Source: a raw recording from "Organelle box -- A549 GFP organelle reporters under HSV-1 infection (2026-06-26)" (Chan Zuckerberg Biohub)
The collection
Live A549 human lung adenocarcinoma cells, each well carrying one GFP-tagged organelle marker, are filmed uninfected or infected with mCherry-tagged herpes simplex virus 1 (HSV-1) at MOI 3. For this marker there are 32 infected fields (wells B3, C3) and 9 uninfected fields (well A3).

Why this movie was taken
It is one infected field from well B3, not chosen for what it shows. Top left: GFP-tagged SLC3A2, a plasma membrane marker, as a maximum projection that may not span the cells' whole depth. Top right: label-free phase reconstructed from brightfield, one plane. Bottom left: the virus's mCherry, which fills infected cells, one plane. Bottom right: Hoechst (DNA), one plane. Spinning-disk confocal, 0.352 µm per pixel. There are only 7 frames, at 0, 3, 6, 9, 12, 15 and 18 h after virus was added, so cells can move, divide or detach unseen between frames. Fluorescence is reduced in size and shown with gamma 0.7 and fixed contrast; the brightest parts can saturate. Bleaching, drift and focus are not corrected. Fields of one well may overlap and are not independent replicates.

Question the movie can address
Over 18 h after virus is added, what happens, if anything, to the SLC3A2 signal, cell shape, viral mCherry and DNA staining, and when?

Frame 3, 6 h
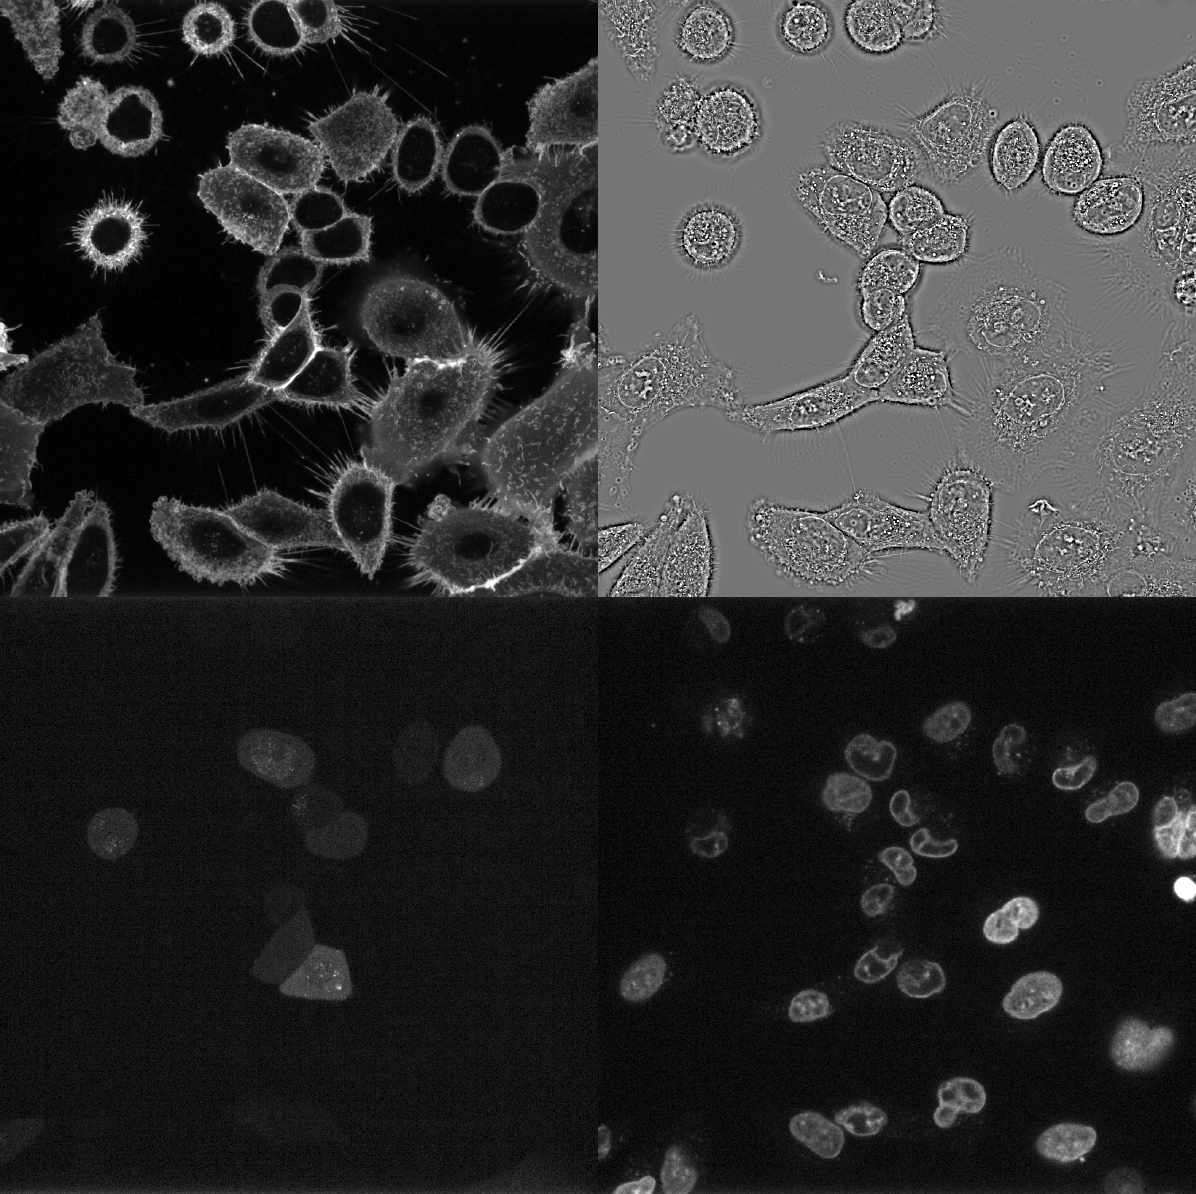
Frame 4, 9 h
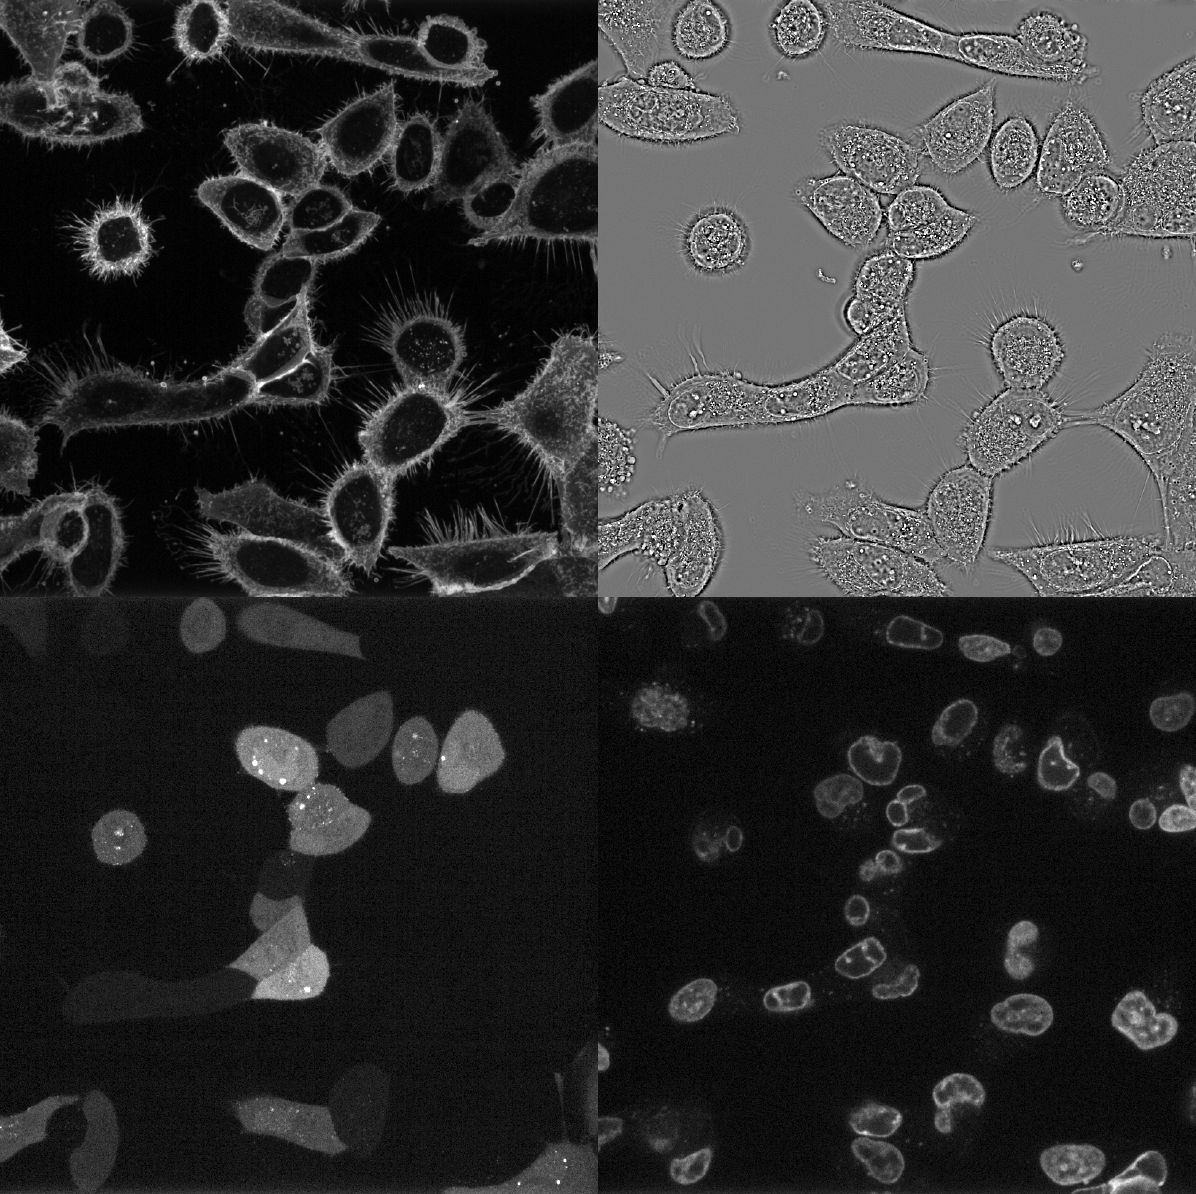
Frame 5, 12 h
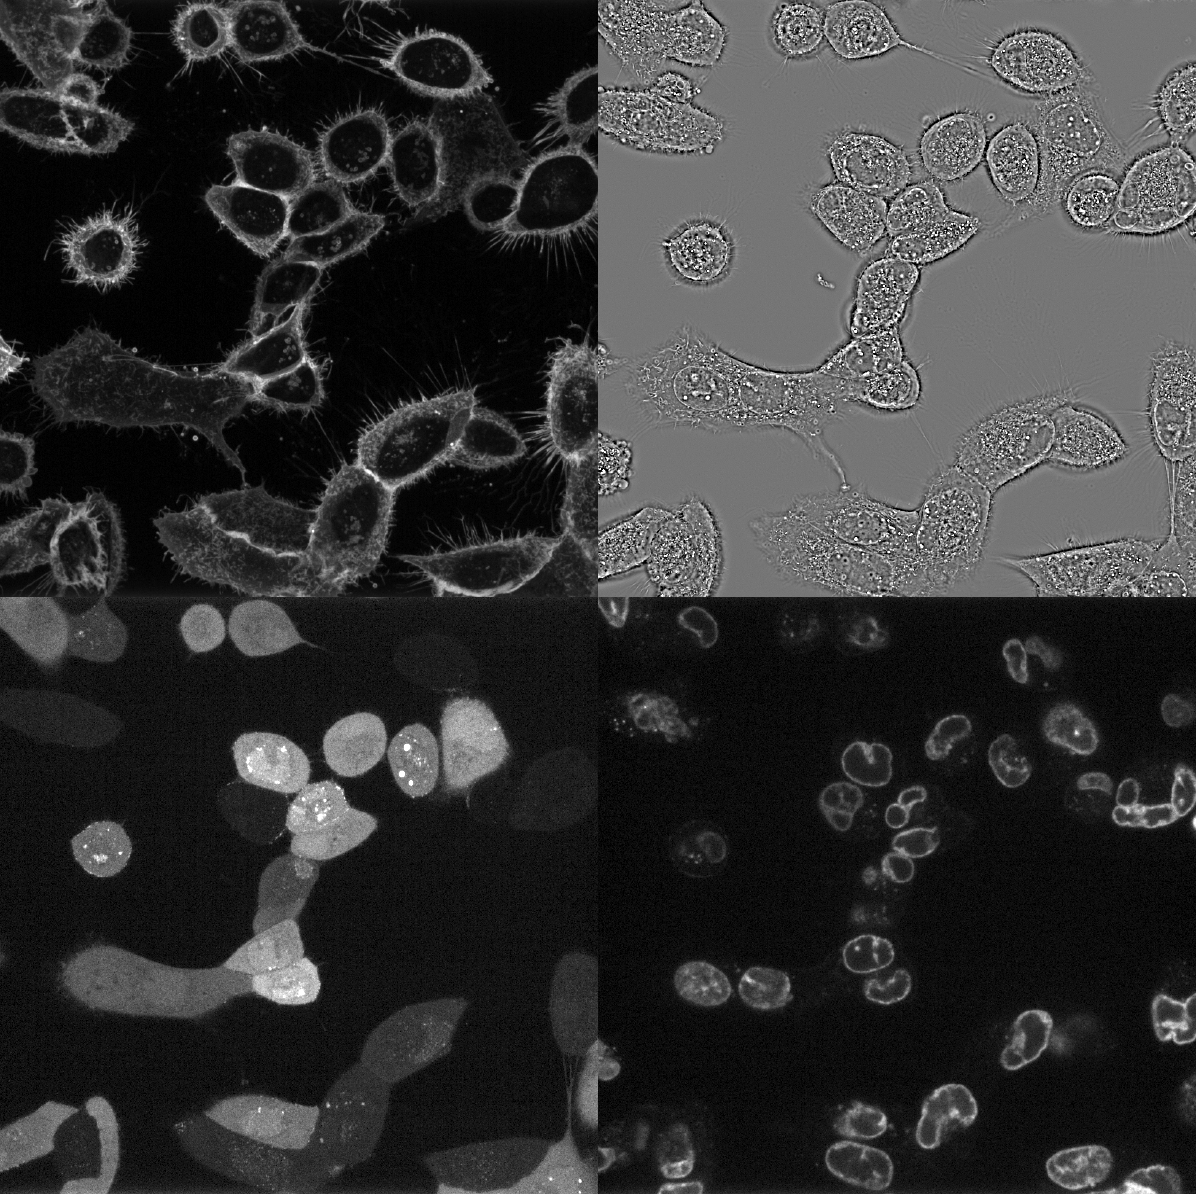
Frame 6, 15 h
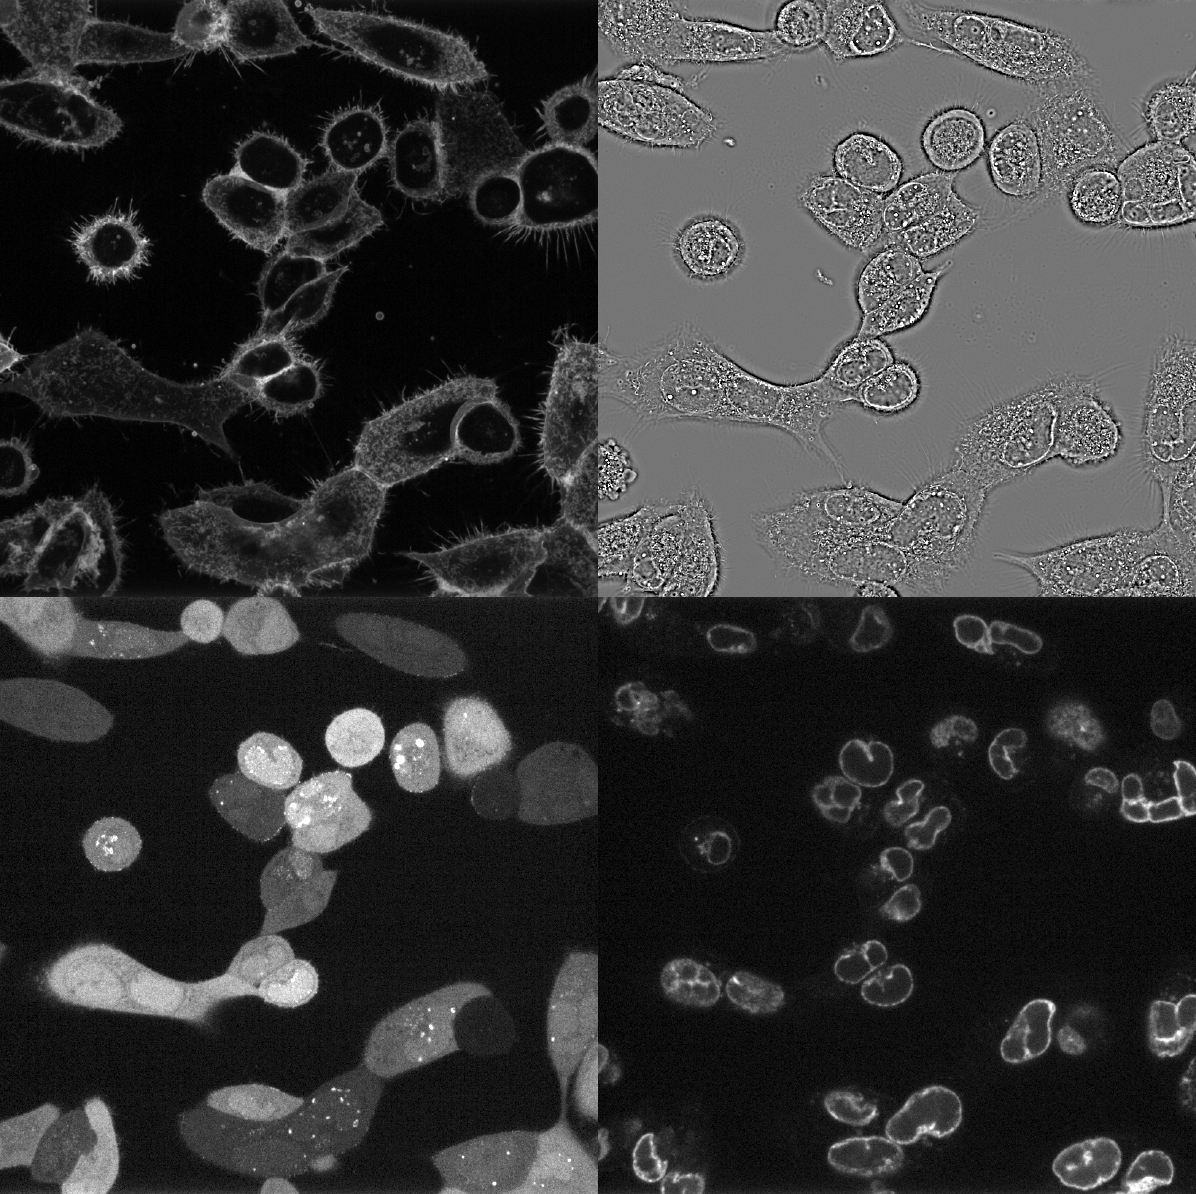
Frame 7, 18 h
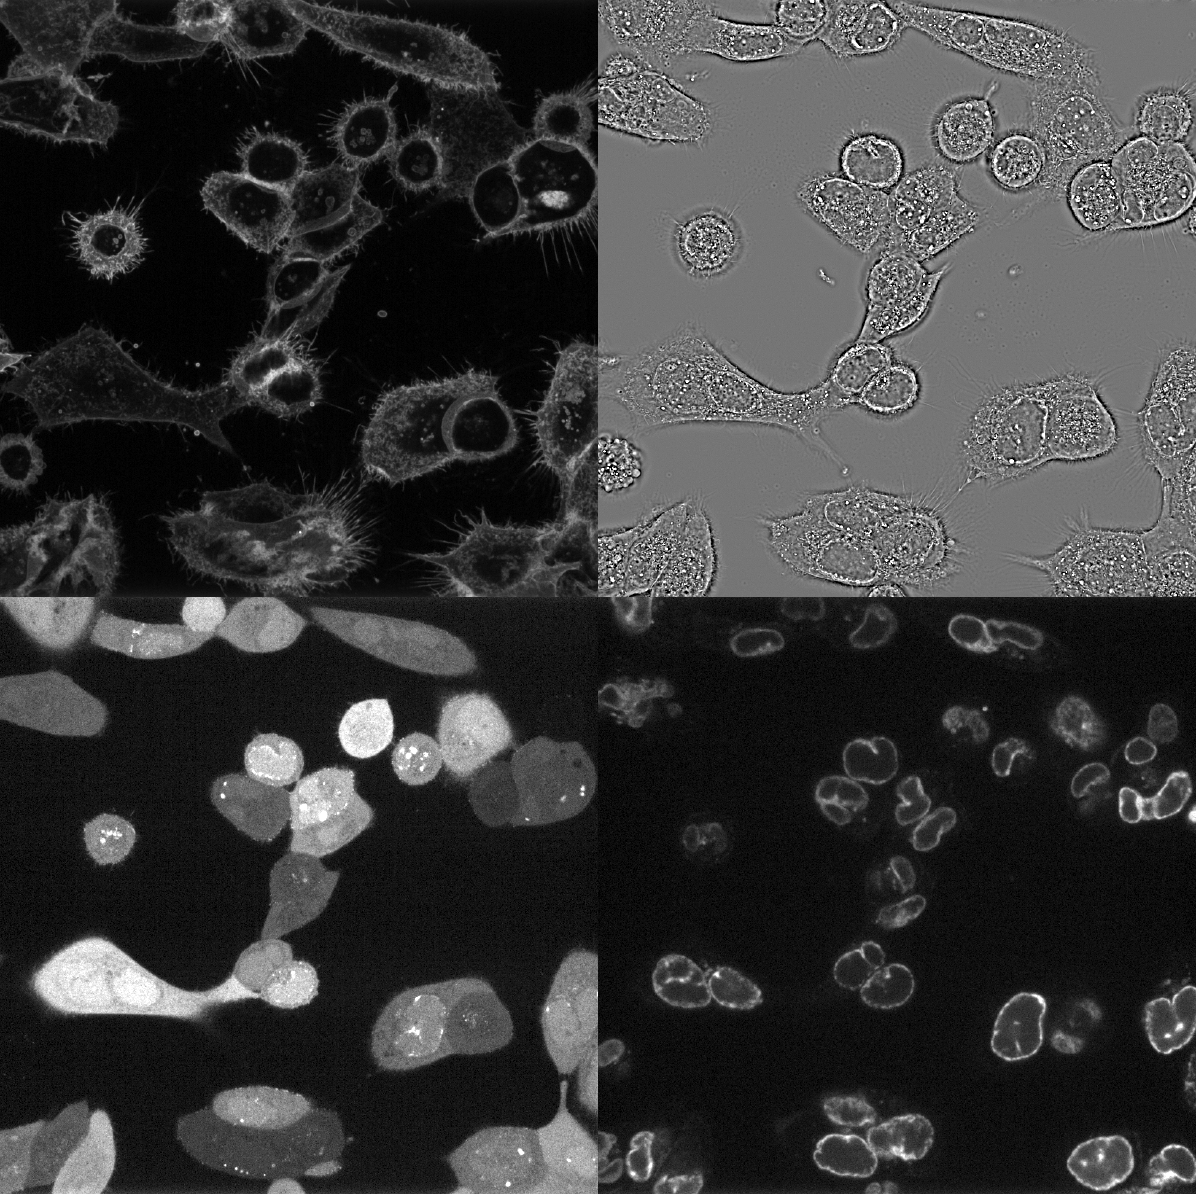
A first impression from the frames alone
Two cells probably merge, and their nuclei then move side by side. The cells are apart at 3 h and touch at 6 h. From 9 h they form one body with no SLC3A2 or phase border and matching mCherry at both ends. At 9 h one nucleus is rim-stained and the other still filled; by 12 h the two lie next to each other, and by 18 h both look more rim-stained. A less infected nucleus may have been brought into an infected cytoplasm. The body also abuts the end pair of the chain, where a clear mCherry step persists, so touching alone does not equalise reporter. Fusion is rare in ordinary HSV-1 infection, which makes the case notable, but fusion itself was not captured.

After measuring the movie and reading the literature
Herpes-infected lung cells merge in pairs
Two lung cells that were clearly apart 3 hours after herpes virus was added had become one cell with two nuclei by 9 hours, and about six other pairs in four infected movies appear to have done the same.

No bleaching, full-depth stack or fusion block is available, so viral cause and open cytoplasm are inferences. What can be seen is strong for the pair in question.

The two cells start apart, each with one nucleus, 76 µm between nuclei and bare substrate between bodies at 3 h. At 6 h they touch, with mCherry near background. At 9 h there is one outline, with no SLC3A2 or phase edge between the nuclei; GFP is 10-39 grey along it but 114 at the border with the neighbouring chain. Viral mCherry matches at both nuclei at each later frame (25/27, 202/206, 543/553, 810/815), while neighbouring nuclei at 9 and 12 h typically differ fourfold. The nuclei approach from 59 to 33 to 21 µm. One measurement is unhelpful: an automatic border contrast is 2.03 before and 2.14 after, because the two spread cells had only a faint contact at 6 h. A maximum projection of limited depth could hide a border in GFP, but it would not make phase and single-plane mCherry agree over four frames.

Other pairs make mixing more convincing. Borders disappear (contrast 9.35 to 1.84; 5.98 to 1.42) and unequal mCherry levels become nearly equal (10.5/30.3 to 105/89; 41/106 to 190/170). In all I count seven candidate mergers, six firm, in four infected fields from two wells. There were no clear mergers in two uninfected fields, but one binucleate cell of unresolved origin, and the search was by eye. Viral cause is likely, not proven.

The reader's suggestion that a less infected nucleus entered infected cytoplasm is not shown. Both partners were dim before contact, and the DNA-stain difference between their nuclei (0.29-0.51 log2) is within that of unfused neighbours (medians 0.56-0.75). Two of five fused pairs measured do keep strongly different nuclei: one in field_B_3_7 differs by 2.02, 1.62 and 1.45 at 9, 12 and 15 h with matched mCherry, against 0.06-0.22 in uninfected neighbours. Focus and tilt are not excluded. I also tested whether dim cells fuse preferentially: 11 of 14 partners were below the median, but by pairs P is about 0.07, so this is open.

HSV-1 fusion is known. The nearest paper opened, PMC5962101, calls it rare without drug or mutation; PMC10675736 shows it varies by strain and gathers nuclei. The strain here is not stated. What remains new is a live case history in A549 cells, and a hint that nuclei sharing a cytoplasm may stay out of step.

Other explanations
(1) Overlap with a hidden border: about 0.06. For: limited projection depth, 3 h gaps, uninformative border contrast for this pair. Against: phase and GFP by eye show no border at four frames, the chain border is plain in the same images, and mCherry matches each time.
(2) Failed division or reopened sister bridge: under 0.02 for the main pair (76 µm apart, bare substrate between). Possible for one field_B_3_7 pair, adjacent at 3 h and linked by a thin bridge at 6 h.
(3) One cell was already binucleate and the other left: under 0.03; single nuclei at 3 and 6 h and the lower-left neighbour is accounted for.
(4) Chance match of mCherry: 5% of neighbour pairs match this well at 9 h and 17% at 12 h; it must also persist with loss of the border.
(5) Fusion of these A549 cells without viral cause: about 0.1; two controls with 0 clear mergers and one unresolved binucleate cell do not exclude it.
(6) Saturation, drift or repeated frames: not the cause; values at 9-12 h are far from saturation and all channels move together.

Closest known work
PMC5962101 (opened, passages), nearest: states that cell fusion rarely occurs in HSV-1 infection; wild-type HSV-1 forms syncytia in Vero cells with salubrinal (fixed, 3 or more nuclei); the gB A855V mutant prefers adjacent uninfected cells. Same: HSV-1 fusion, lost borders. Differs: drug or mutant, fixed Vero cells, two-nucleus cells not scored.
PMC10675736 (opened, passages): of two HSV-1 strains, one fuses strongly with nuclei gathered, the other only a little. Same: strain-dependent fusion and gathered nuclei. Differs: fixed Vero cells, 24 h, low dose, no cell histories.
PMC10892784 (opened, passages): syncytial strain ANG and its gB; assay without virus.
PMC13556964 (opened, passages): review of syncytial HSV-1. PMC7948757 (opened, passages): live staging in fibroblasts, no cell fusion in passages read.
LEFT AS NEW: only that individual pairs can be followed live in A549 from separate cells to one body, with reporter equalising, and that some nuclei then keep different DNA patterns.

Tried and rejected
Low-reporter selectivity: tested and not established (11 of 14 below median; P 0.02 if cells are independent, 0.07 by pairs). Automatic border contrast: useful for three pairs, uninformative for the main pair (2.03 to 2.14), and contradictory for the top pair at 15 h (3.51), so that pair is called weak. The fraction of nearby nuclei with low border contrast does not differ usefully between infected fields (0-0.12) and controls (0-0.14), so it gives no rate. The claim that the main pair's nuclei are unusually different: rejected. Apparent recovery of a rim-stained nucleus at 12 h: dropped, the body flattened and there is one plane. Automatic splitting failed at 15-18 h; seeded splitting was used, with the 18 h areas ignored. Nuclear mCherry points in field_B_3_7 at 12 h disagreed by up to 1.15 log2: they hit bright nuclear spots; medians agree for one pair (150/156), while for the other two the segments spilled into neighbours (163/223, 177/130), so their 12 h equality is unproven, though they agreed at 9 h (44/44, 47/47).

